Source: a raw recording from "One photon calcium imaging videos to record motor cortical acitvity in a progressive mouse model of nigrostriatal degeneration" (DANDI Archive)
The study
The authors image primary motor cortex (M1) repeatedly in freely moving MitoPark mice, which gradually lose nigrostriatal dopamine neurons, and in controls, during a reach-to-grasp task. They ask how cortical activity and skilled movement relate to declining striatal dopamine.

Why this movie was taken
It is one of many longitudinal sessions, here control (non-parkinsonian) mouse ncb1830 at the 20-week age point. Excitatory neurons, listed as layer 5 corticospinal cells, express viral CaMKII-GCaMP6f (brighter when calcium rises as a neuron fires). M1 is seen from the side through an implanted prism GRIN lens with a head-mounted one-photon microscope. Left: fluorescence, with out-of-focus glow; blood vessels look dark. Right: same field, local dF/F minus its 25 px blur, which removes field-wide changes, zeroed at each pixel's 25th percentile, black -0.4% to white +4.7%; vessel edges can show with motion or width changes. Recorded at 20 Hz, 7 raw frames averaged per movie frame (0.35 s); 171 frames, 0 to 59.45 s, an excerpt (raw frames 18982-20178 of 25324). One blank raw frame was replaced. No motion or bleaching correction was applied here. Reach times and scale are not given. The excerpt was not chosen for its content.

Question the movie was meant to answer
Which neurons in this field change their calcium signal, when, and are the changes isolated or shared?

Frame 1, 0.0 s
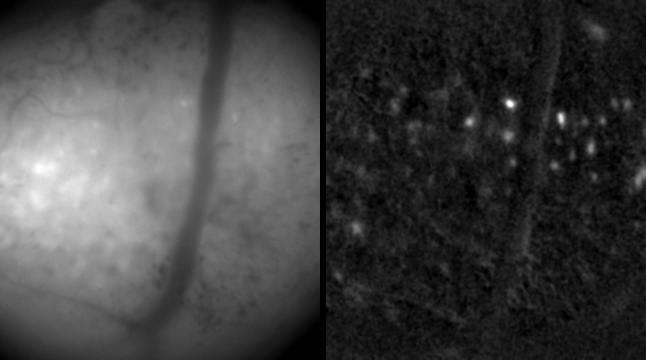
The excitatory neurons of this mouse's motor cortex, listed as layer 5 corticospinal cells, carry M1 output toward the spinal cord and help shape reaching and grasping. When such a cell fires, calcium enters through voltage-gated channels and binds GCaMP6f, which brightens within tens to hundreds of milliseconds and fades more slowly as calcium is cleared, so each 0.35 s frame reports recent spiking, not single spikes. Dopamine is known to modulate M1 excitability and plasticity; this control animal shows how the network behaves without progressive dopamine loss. The question here is whether cells signal alone or together.

At this moment activity is sparse but already under way. Roughly a dozen or more compact, soma-sized spots stand above their own quiet level, strongest in two cells on opposite sides of the large vessel, which is probably a penetrating one. Most lie in a band crossing the vessel, perhaps a cell-body layer or simply where labelling and focus are best. The brightest resting fluorescence contains few active spots, so it probably reflects dense expression and out-of-focus glow rather than firing. Several cells are elevated together, but one frame cannot separate shared onset from overlapping decays. The faint vessel edge probably reflects motion or a width change, not neural calcium.

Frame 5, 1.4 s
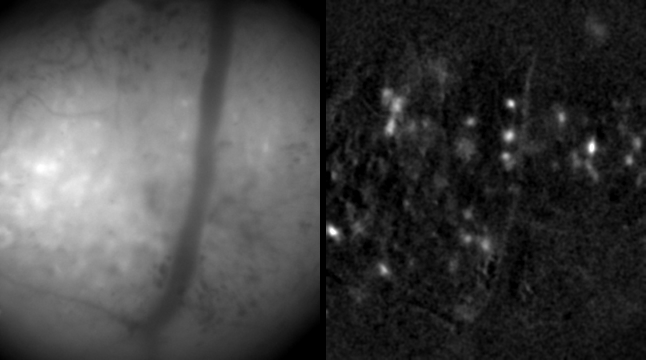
The active population is turning over, with cells joining in sequence rather than all together. The cell beside the vessel that was strongest at the start stays bright for over a second, longer than a GCaMP6f signal from one brief burst usually lasts, so it probably keeps spiking. Its neighbour farther from the vessel peaks near 0.3 s and then fades. Deeper in the same column along the vessel, another spot rises by 0.7 s, while across the vessel one cell strengthens as the early leader there declines. In a lower pair, one cell peaks at about 0.7 s and the adjacent one follows.

From 1.0 s a tight trio and two lower-left cells brighten together within about one frame, hinting at shared input. However, streaky texture and a shifted vessel edge appear then too, so the tissue probably moved; the trio's continued growth as compact spots favours real calcium. Whether the mouse was reaching is unknown.

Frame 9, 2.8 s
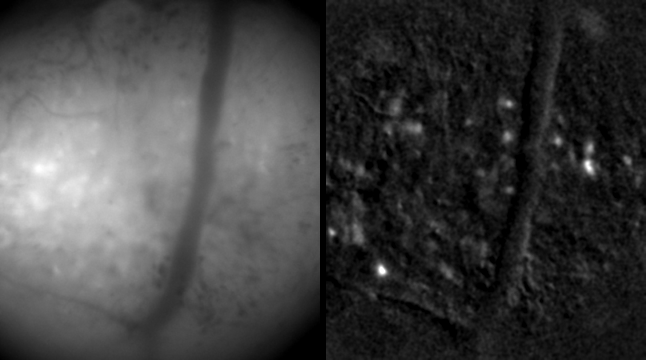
The active set keeps turning over, with some cells rising as a neighbour fades while a few others keep firing. Across the vessel, the cell that led at 1.4 s fades as one just below it rises from 1.7 s and dominates by 2.8 s. Another pair close to the vessel makes a similar switch, too far apart to be one cell shifting. Among so many active cells such pairings can arise by chance, so they do not show that one cell drives the next. In the column beside the vessel, the upper two cells stay elevated, so they probably keep spiking, while a lower cell rises and falls within about a second, peaking near 2.1 s, as a brief burst would.

The trio dims together, consistent with calcium clearance after a shared event. The two lower-left cells part company: one strengthens and holds while the other fades, so any shared onset did not bring equal sustained drive.

By 2.8 s the vessel darkens along one side and brightens along the other, pointing to sideways tissue movement more than dilation; the patch newly raised beside the trio is therefore less certain.

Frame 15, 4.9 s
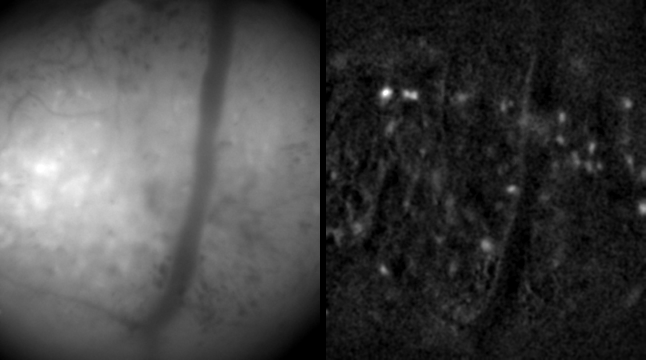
Many cells join before earlier ones wind down, so the population reaches its broadest overlap so far, about two dozen sites at 3.8 s. Recruitment is concentrated between 3.1 and 3.8 s, when tissue displacement has largely settled, so some input may be shared, yet peaks still differ. On the far left of the band, two neighbouring cells that were not bright at 2.8 s rise together from 3.1 s, then diverge: one keeps strengthening past 4 s, probably through continued spiking, while its partner weakens. A deeper cell near the vessel starts at about the same time, peaks near 3.5 s and declines gradually.

In the column along the vessel, the upper two cells fade, a third peaks near 3.5 s, and a fourth, faint at 2.8 s, peaks near 4.2 s. This order suggests staggered recruitment, but does not show that one cell drives the next. Across the vessel, the dominant cell gives way to several moderately active neighbours. The strong lower-left cell dims over about two seconds, consistent with tapering firing plus calcium clearance.

Tissue movement returns at 4.9 s, but a second compact spot that appears beside the weaker partner then remains once the shift is allowed for, so it is probably another cell starting to fire.

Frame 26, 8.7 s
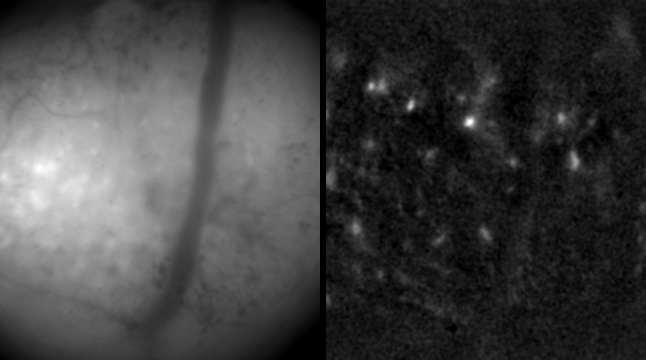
Single neurons now fire strong, mostly separate bursts against a few longer-lasting ones, as the overlap thins to about a dozen active sites. A cell in the upper band brightens sharply by 5.6 s, then fades over about three seconds, as a burst followed by calcium clearance would. A deeper cell rises modestly at 5.6 s, peaks at 6.3 s and drops by 7.0 s, while its lower neighbour is strongest around 7.0-7.3 s. A cell beside the vessel fades by 6.3 s and brightens again at 7.0 s, so it probably fired twice. Across the vessel, one cell stays elevated from 5.6 s and another joins it by 7.0 s; the left-edge cell also holds, suggesting sustained spiking. Beside the far-left pair, the adjacent spot that started at 4.9 s stays up through about 6 s and then fades in place, as a separate cell would.

At 8.7 s a cell dominates below the fading upper one, which remains faintly in place, so this is not displacement. It lies where a cell peaked near 0.3 s, so it is probably the same neuron firing again rather than a new one. Upper-left spots emerge amid movement texture at 8.0 s; their onset is less certain.

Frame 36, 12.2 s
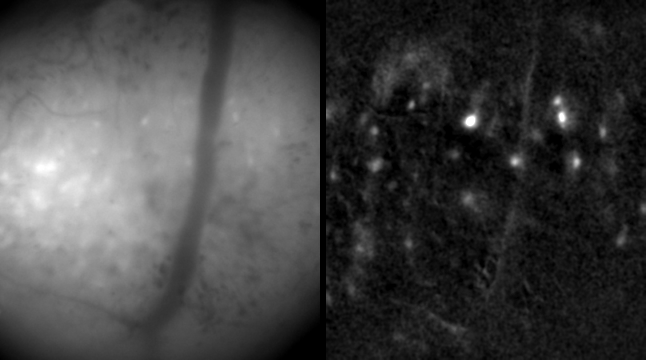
Single cells keep firing in staggered bursts, and some now show what are probably their dendrites. The cell that led at 8.7 s dims until about 10.5 s, then brightens well beyond its earlier level by 11.2 s and stays high, so it probably fired a second, more sustained volley. On the far left, two adjacent cells light up by 9.8 s; as they fade, a deeper neighbour peaks around 11.2 s. This neighbour, the leader and a cell peaking near 10.5 s each show a thin process running the same general way. These are probably apical dendrites, as expected of pyramidal neurons seen from the side, though brightness cannot separate dendritic calcium from scattered light.

Small groups also act together: an upper-left cluster rises by 11.2 s and has largely faded at 12.2 s, as a pair across the vessel brightens. Vessel edges reveal movement then, but the pair's compact spots favour calcium. The diffuse upper-left patch is less certain. Shared activity thus remains local.

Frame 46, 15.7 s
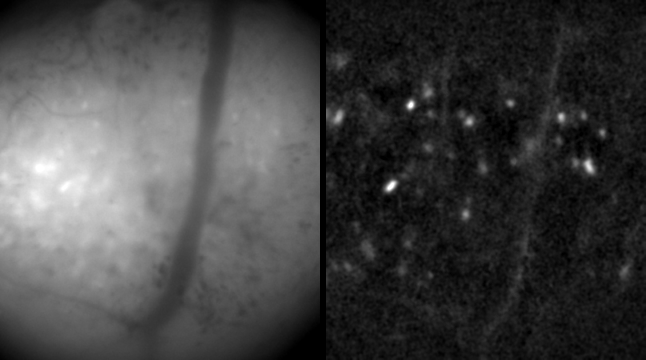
The population widens again, from about 8 active sites near 9.8 s to about 16-20 held from 13 to 15.7 s, through overlapping bursts of different lengths. By 12.9 s two well-separated cells left of the vessel have switched on, among about a dozen onsets within 0.7 s, so some drive may be shared. The deeper one peaks by 13.3 s and then fades over about two seconds, like a brief volley followed by calcium clearance. The other, also visible in the raw fluorescence within the densely labelled region, strengthens by 14.0 s and stays bright at 15.7 s, so it probably keeps spiking: similar onset, but cell-specific duration.

The 12.2 s leader dims over about three seconds, probably through tapering firing. Across the vessel, a cell below the bright pair joins by 14.0 s and fades, and a lower neighbour dominates by 15.7 s. An upper-left cell, quiet from 12.9 to 14.0 s, returns at 14.7 s and strengthens.

Raw fluorescence over the whole field also climbs by roughly 1-1.5%, which could be out-of-focus calcium or a change in blood volume. The diffuse upper-left patch fades slowly and is equally ambiguous. Haze beside the vessel lasts from about 13 s to the end of this interval, longer than the edge movement near 15.0 s, so it is probably partly out-of-focus calcium.

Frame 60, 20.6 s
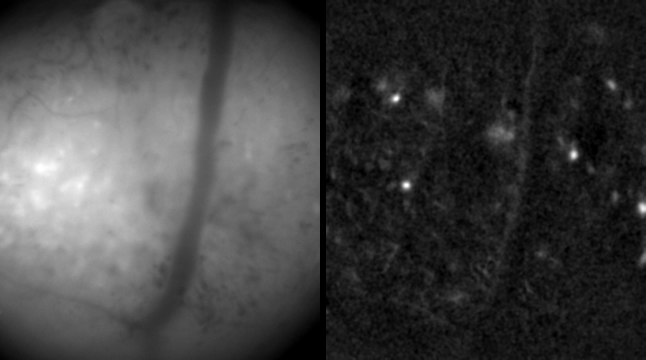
The network passes through a brief stretch of shared local activity, then thins from nearly twenty active sites to about six strongly or moderately firing cells. At 16.4 s several upper-left cells and a group beside the vessel are bright together; most have faded by 17.5 s, so any common drive was probably short and local.

Several neighbouring pairs then switch. In the densely labelled region, the earlier leader dims over about three seconds while the adjacent cell appears at 16.4 s, peaks around 18.2-18.9 s and remains bright. Both are visible at once, so this is not one cell shifting. Across the vessel, the dominant cell likewise yields to its upper neighbour, which keeps firing, and two cells at the far edge join by 18.2 and 18.9 s and persist. An upper-left pair switches between 18.9 and 19.9 s. These exchanges fit local competition or successive inputs, but could equally be coincidence among independently timed cells.

A broad, soft patch in the upper band swells and fades around 18.9 s, and another beside the vessel strengthens by 20.6 s; these are probably out-of-focus cells or neuropil, though the latter lies near a moving vessel edge.

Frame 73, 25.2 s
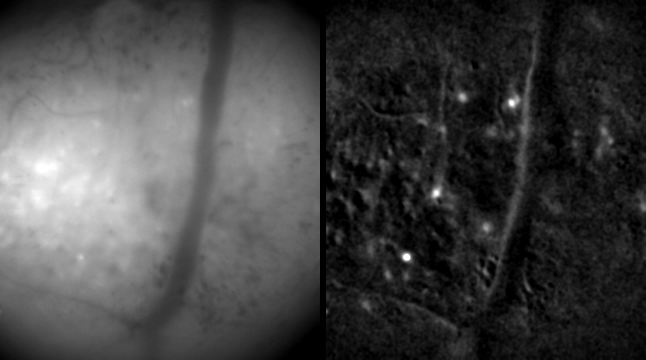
After a brief lull at 21.3 s, when most of the previously active cells have dimmed, the network switches to a modest new set of neurons. By 22.0 s about a dozen sites are up: one upper-left cell, a tight group beside the vessel and a vertical string across it, which could be stacked somata or part of a dendrite. Shared drive is possible, but their later courses differ. The upper-left cell fades while its neighbour strengthens by 23.8 s. A lower-left cell and one beside the vessel, both weak at 22.0 s, brighten strongly by 23.1 s, even in raw fluorescence. The lower-left cell peaks near 24.1 s at about 10% above its own baseline and both stay bright at 25.2 s, so they probably keep spiking. The vessel-side cell lies where the leader stood at 0.0 s, so it is probably the same neuron re-recruited.

The soft patch beside the vessel at 20.6 s overlies the spots that resolve here, favouring neuronal calcium over edge movement.

Two compact spots begin at 24.8 s, before tissue movement outlines the vessels at 25.2 s, so they are probably real firing. The line above one follows a faint vertical shadow in the raw image, so it is probably a small vessel rather than a dendrite. Raw fluorescence across the field also peaks with this movement, so focus or blood volume may contribute to that shared rise.

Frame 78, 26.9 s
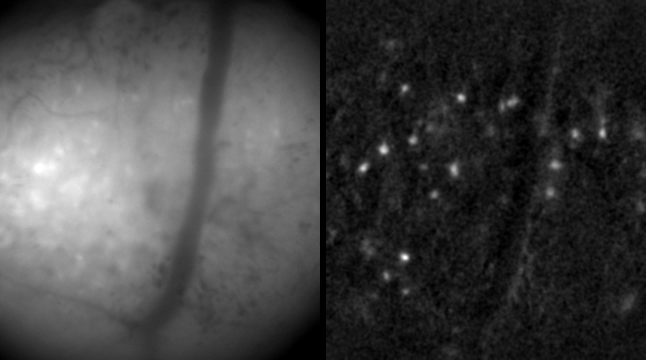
Many neurons become active together, the broadest overlap since the switch at 22.0 s, and then fade at different rates. By 25.9 s, as the movement texture clears, two adjacent far-left cells, a cell in mid-column and a well-defined pair across the vessel are up. The far-left pair peaks together at 26.2 s and dims by 26.9 s, consistent with brief shared input followed by calcium clearance, while the mid-column cell stays bright. An upper-left cell follows at 26.2 s, and another cell close to the vessel joins only at 26.9 s, so recruitment is still staggered. The lower-left leader remains visible but loses about half of its 24-25 s signal, as tapering firing would produce, while two neighbours strengthen.

The two compact cells that started at 24.8 s outlast the texture, one fading over about a second, whereas the line above it vanishes, as a vessel edge would. The animal may have moved as this group was recruited, but tissue motion obscures some onsets and no behaviour is shown.

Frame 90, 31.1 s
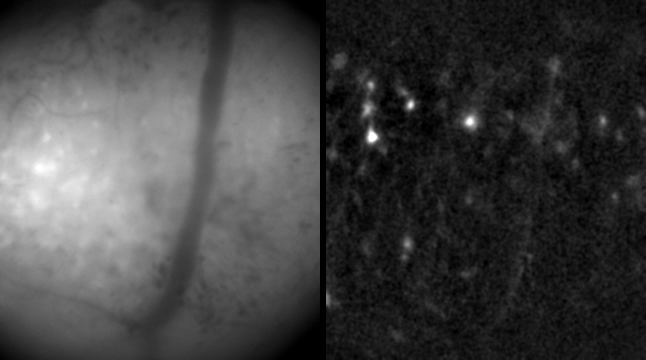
The broad group winds down together and a few strongly firing neurons replace it. Most cells active at 26.9 s dim by 28.3 s, consistent with firing stopping and calcium clearing; the exception is a cell across the vessel, which peaks at 27.6 s and then fades.

By 29.0 s a far-left cell, an upper-left cell and one nearer the vessel have risen together. Movement texture clouds that onset, but all three persist as compact spots at 29.7 s, when most of the field is quiet, so the calcium signal is real and some input may be shared. They then diverge: the upper-left and vessel-side cells strengthen and hold, probably by continued spiking, while the far-left cell dims at 30.4 s and rebounds strongly by 31.1 s, as a second volley would, visible even in raw fluorescence. Two spots above it form a column; the upper was already bright while it was dim, favouring separate cells over one dendrite. The vessel-side cell's neighbour flares only briefly at 30.4 s. Haze along the vessel is weak evidence of firing.

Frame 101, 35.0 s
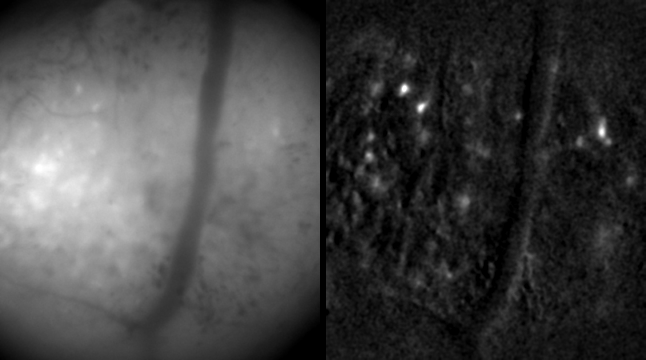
Several neurons are briefly recruited together, and activity then narrows to new local groups. At 31.8 s, before strong movement texture appears, four spots between the upper band and mid-column rise as cells across the vessel strengthen, so this overlap is real calcium and some input may be shared. Their fates differ: one keeps brightening until about 32.9 s before fading, while the others dim sooner, so sustained firing again looks cell-specific. The far-left leader and the cell above it peak together at 31.8 s, then decline over about three seconds, consistent with tapering spikes plus calcium clearance.

By 34.3 s an upper-left pair has switched on beside the now-quiet upper-left cell. Both strengthen by 35.0 s and show in raw fluorescence, as does a cell across the vessel that has been building since 33.6 s. A vessel-side cell builds from about 33.2 s, peaks at 34.3 s and then fades gradually.

Vessel-edge contrast at 35.0 s is reversed from 32.5 s, favouring back-and-forth tissue movement. The soft mid-column spot brightens even when this shift is allowed for, so it is probably an active, slightly out-of-focus cell.

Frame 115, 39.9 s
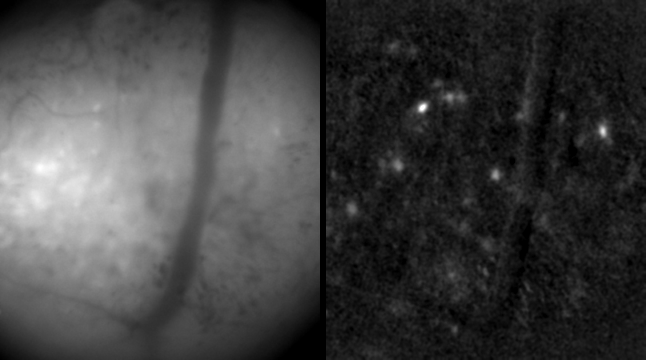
Activity is carried by two persistently active neurons, with brief local recruitment around them. After 35.0 s the upper-left pair separates: the upper cell fades by 37.4 s, while its partner dims at 36.7 s, recovers strongly by 37.4 s and stays bright through 39.9 s. A cell across the vessel follows a similar dip and recovery, so both probably fired renewed volleys. A focus shift could have added to their shared dip because movement texture also changed, but both stay bright at 39.9 s without that texture.

During this dip a different group brightens, including two compact cells just across the vessel; the lower one fades over the next second or so, as after a brief burst. By 39.2 s a cell in the densely labelled region flares and then weakens, while a mid-column cell, faint then, strengthens by 39.9 s, as do two spots beside the upper-left leader.

The soft mid-column spot peaks at 35.3 s and fades over about a second and a half, a course more like calcium clearance than vessel-edge movement.

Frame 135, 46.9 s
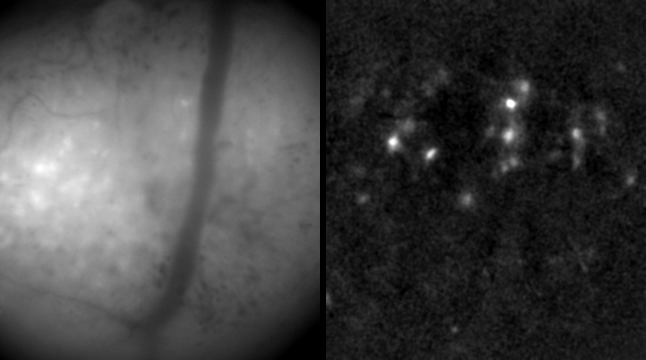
The two persistent leaders fade, a small group flashes, and the network then recruits a broader set. The upper-left leader is dimmer by 42.3 s and barely visible at 43.4 s. The leader across the vessel also declines, but an adjacent cell beside it starts near 40.3 s and is the brighter spot through 42-43 s, so what seems to be one long-lasting neuron is two cells overlapping. A cell just across the vessel is active at 43.4-44.4 s. Movement texture makes fainter spots from 40.9 s uncertain and is strongest at 43.8 s.

Once it clears, two upper-left cells and the mid-column cell, well apart from one another, rise together at 44.4 s and peak together near 45.1 s, as a brief shared input would produce, then fade.

By 46.9 s a column beside the vessel, two cells to its left and one across the vessel are bright together without that texture. The column's strongest cell, visible in raw fluorescence, and the one below it were already faint at 45.8 s, so they joined the rise early. Vessel-side and cross-vessel groups also appeared at 22.0 s, and the column's strongest cell matches sites bright at 0.0 and 23.8 s, hinting at re-recruitment of some of the same neurons.

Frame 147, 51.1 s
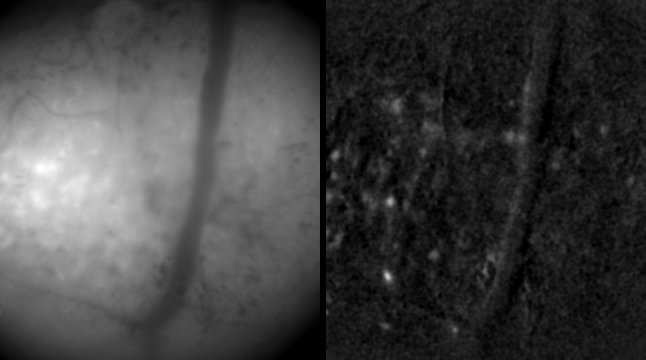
The broad group breaks up in stages, as activity spreads across the vessel while a few deeper cells flare. The two cells left of the column fade from 47.6 s, while neighbours across the vessel join the cell already active there; this local cluster is fullest around 48-49 s and mostly gone by 50.4 s. Raw fluorescence over the whole field rises by about 1.5% as the cluster forms, so a shared drive, out-of-focus calcium or a blood-volume change may accompany it. The order does not show that one group drives the other.

Within the column, the strongest cell declines over about three seconds, consistent with tapering spikes plus calcium clearance. The cell below it dims at 48.3 s, recovers by 49.0 s, and is joined by an adjacent cell by 49.7 s, so it probably fired a second volley.

Two deeper cells flare at 48.3 s, alongside the cross-vessel cluster rather than after it; the stronger returns more weakly by 50.4-50.7 s. A lower-left cell, already up at 50.4 s, strengthens by 51.1 s, when tissue movement outlines the vessel and makes the faint spots at the far left unreliable.

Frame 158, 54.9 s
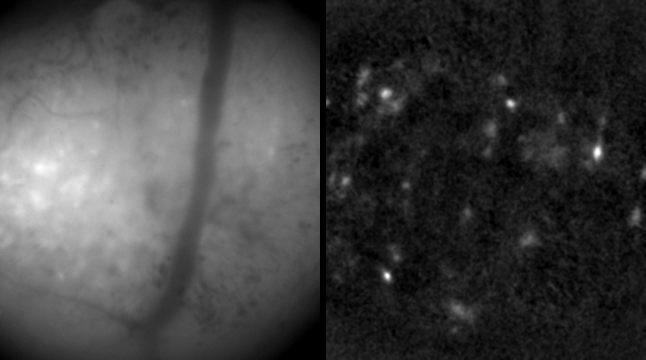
The network recruits another group in steps, then passes activity to a new set of neurons. An upper-left cluster appears at 51.4 s, after the vessel outlines have weakened, and by 51.8 s cells on both sides of the vessel are up with it, so this overlap is probably real calcium and some input may be shared. Most of the cluster fades by 53.2 s, though its largest spot lingers. A vessel-side cell and a cell left of mid-column both peak near 52.9 s; a faint process slants away from the latter and is probably a dendrite. Most dim by 54.2 s as spiking stops and calcium clears, while the lower-left cell builds to about 53.5 s and is still bright at 54.9 s, so it probably fires for several seconds.

By 54.9 s, without vessel outlines, an upper-left cell beside the fading earlier one and a cell near the vessel have switched on. A cell across the vessel, active since about 53.2 s, strengthens sharply and shows in raw fluorescence; the thin line above it may be its apical dendrite. Soft patches low in the field and across the vessel are probably out-of-focus cells or neuropil.

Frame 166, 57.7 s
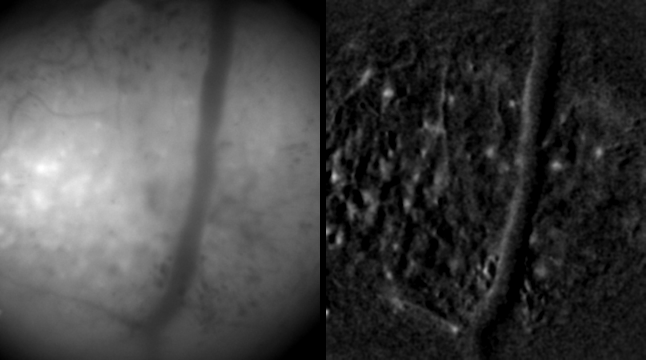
The last broad group winds down cell by cell, with a few neurons outlasting the rest before tissue movement hides much of the field. The upper-left cell peaks near 55.6 s, loses about half its signal in roughly a second and then lingers, as tapering spikes and calcium clearance would produce. The cross-vessel leader and the lower-left cell are weaker by 56.0 s, so the lower-left cell's long firing has probably slackened, but the cross-vessel leader stays visible to 57.7 s. A column cell beside the vessel, faint at 54.9 s, brightens by 55.3 s and holds through 56.7 s, probably by continued spiking, while the softer signal above it shrinks to a short tail, perhaps its dendrite. A cell across the vessel joins at 55.3 s and fades more quickly. The low soft patch is nearly gone by 56.0 s.

At 57.4-57.7 s strong movement outlines both large and small vessels. The vertical line that appears then resembles the small vessel inferred at 25.2 s, so the branching spot on it is not secure evidence of firing. The new compact spot across the large vessel persists when the shift is allowed for and probably is calcium. The animal may have moved, but no behaviour is shown.

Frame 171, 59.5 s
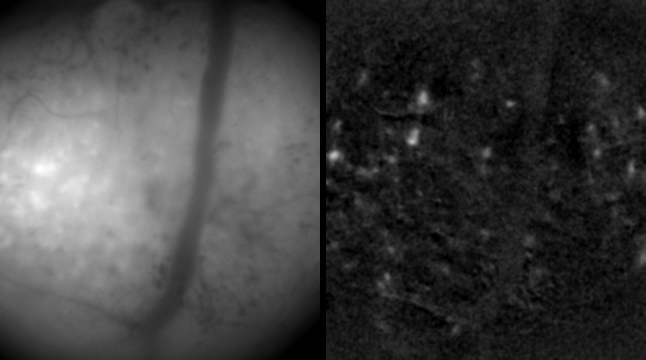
The network emerges from the movement with a few cells still active, then recruits a new, widely spread set as the excerpt ends. By 58.4 s the vessel outlines have weakened, yet a cell near the vessel and two across it remain bright; one of those two fades by 59.1 s while the other persists, so their calcium clears independently. The spot on the vertical line disappears with the line, as a vessel branch would, while a separate compact spot just beside it remains until about 58.8 s and is more likely a cell.

A far-left cell switches on at 58.8 s and holds, probably by continued spiking, while a deeper cell beside the vessel flares and fades. One upper-left cell starts at 59.1 s and strengthens by 59.5 s, when its lower neighbour joins abruptly and more cells appear across the vessel. Shared input is possible, but onsets are staggered. The curved line near the upper cell follows a fine vessel, so it probably reflects slight movement, not a dendrite.

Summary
Excitatory neurons in this control mouse's motor cortex signal through spiking-driven calcium entry, which GCaMP6f reports as rapid brightening and slower fading. Throughout the minute a small, changing minority is active while most of the field stays near its own resting level. Overlap is broadest early: about 15 sites are up at 0.0 s, about two dozen at 3.8 s, and 16-20 from 13 to 17 s. It thins to about 5 near 21.3 s, recovers to 16-19 at 25.9-27.3 s, and then averages about 11, with smaller groups at 31.8, 44.4-45.1, 46.9-48.3 and 51.8 s. Each breaks up cell by cell, usually within a few seconds, and the longest-lasting cells probably keep spiking. Two neurons dominate around 37-40 s. Tissue movement stays below about one pixel and is strongest near 43.8 and 57.7 s; a widely spread set is rising at 59.5 s. No dopamine effect or link to reaching can be read from this excerpt.

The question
Largely answered for timing, only partly for sharing. Many soma-sized cells in the upper band and mid-column change their signal, as do some at the lower left and across the vessel. Changes are mostly individual with modest sharing: onsets cluster somewhat more than in time-shuffled traces (p about 0.004), but the fluctuation in how many cells are active at once is within chance (p about 0.07). Activity does not visibly pass between neighbours: 32% of onsets have a fading neighbour, against 30% expected by chance. In macaque motor cortex, too, coactivity and sequences were unrelated to distance (PMC12192352). Raw fluorescence over the whole field also rises and falls between about -1.6% and +2.1%, a shared change the local display removes. Frames of 0.35 s and slow decay blur exact synchrony. Movement obscures some onsets near 1.0, 25.2, 43.8 and 57.4 s, and overlapping light leaves cell identity unconfirmed.

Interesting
1. Two vessel-side column cells are active near each other in time at 0-1.4, 22-24 and 47 s. Their traces correlate at r = 0.51, exceeded by about 2% of time shifts, but the pair was picked for its overlap and the upper cell also fires alone near 14-16 and 55 s. Confidence: moderate for the same cells, low for an ensemble. Test: motion-correct, extract cells across the session and compare co-activity with time-shuffled traces.

2. Cells that rise together often differ in duration (12.9-15.7 s, 29.0-31.1 s). A shared trigger may be followed by cell-specific input or excitability; differing calcium clearance or sensor level could also contribute. Confidence: high for the difference, low for the cause. Test: infer spikes by deconvolution, and record from identified cells electrically.

3. The whole-field glow is high near 5, 13-15.5, 25.2, 32 and 48.6 s and tracks the number of active cells (r about 0.5 after removing the trend). An earlier session of this mouse shows a weaker link (r about 0.3), and another control no clear one. Out-of-focus neuronal calcium, blood volume, focus or illumination could produce it; it appears over the vessel too. Recruitment itself does not clearly follow movement: onset counts barely correlate with frame-to-frame displacement. Confidence: moderate for the link here, low for its cause. Test: record a calcium-insensitive fluorophore in parallel and align both with video, accelerometer and reach times.

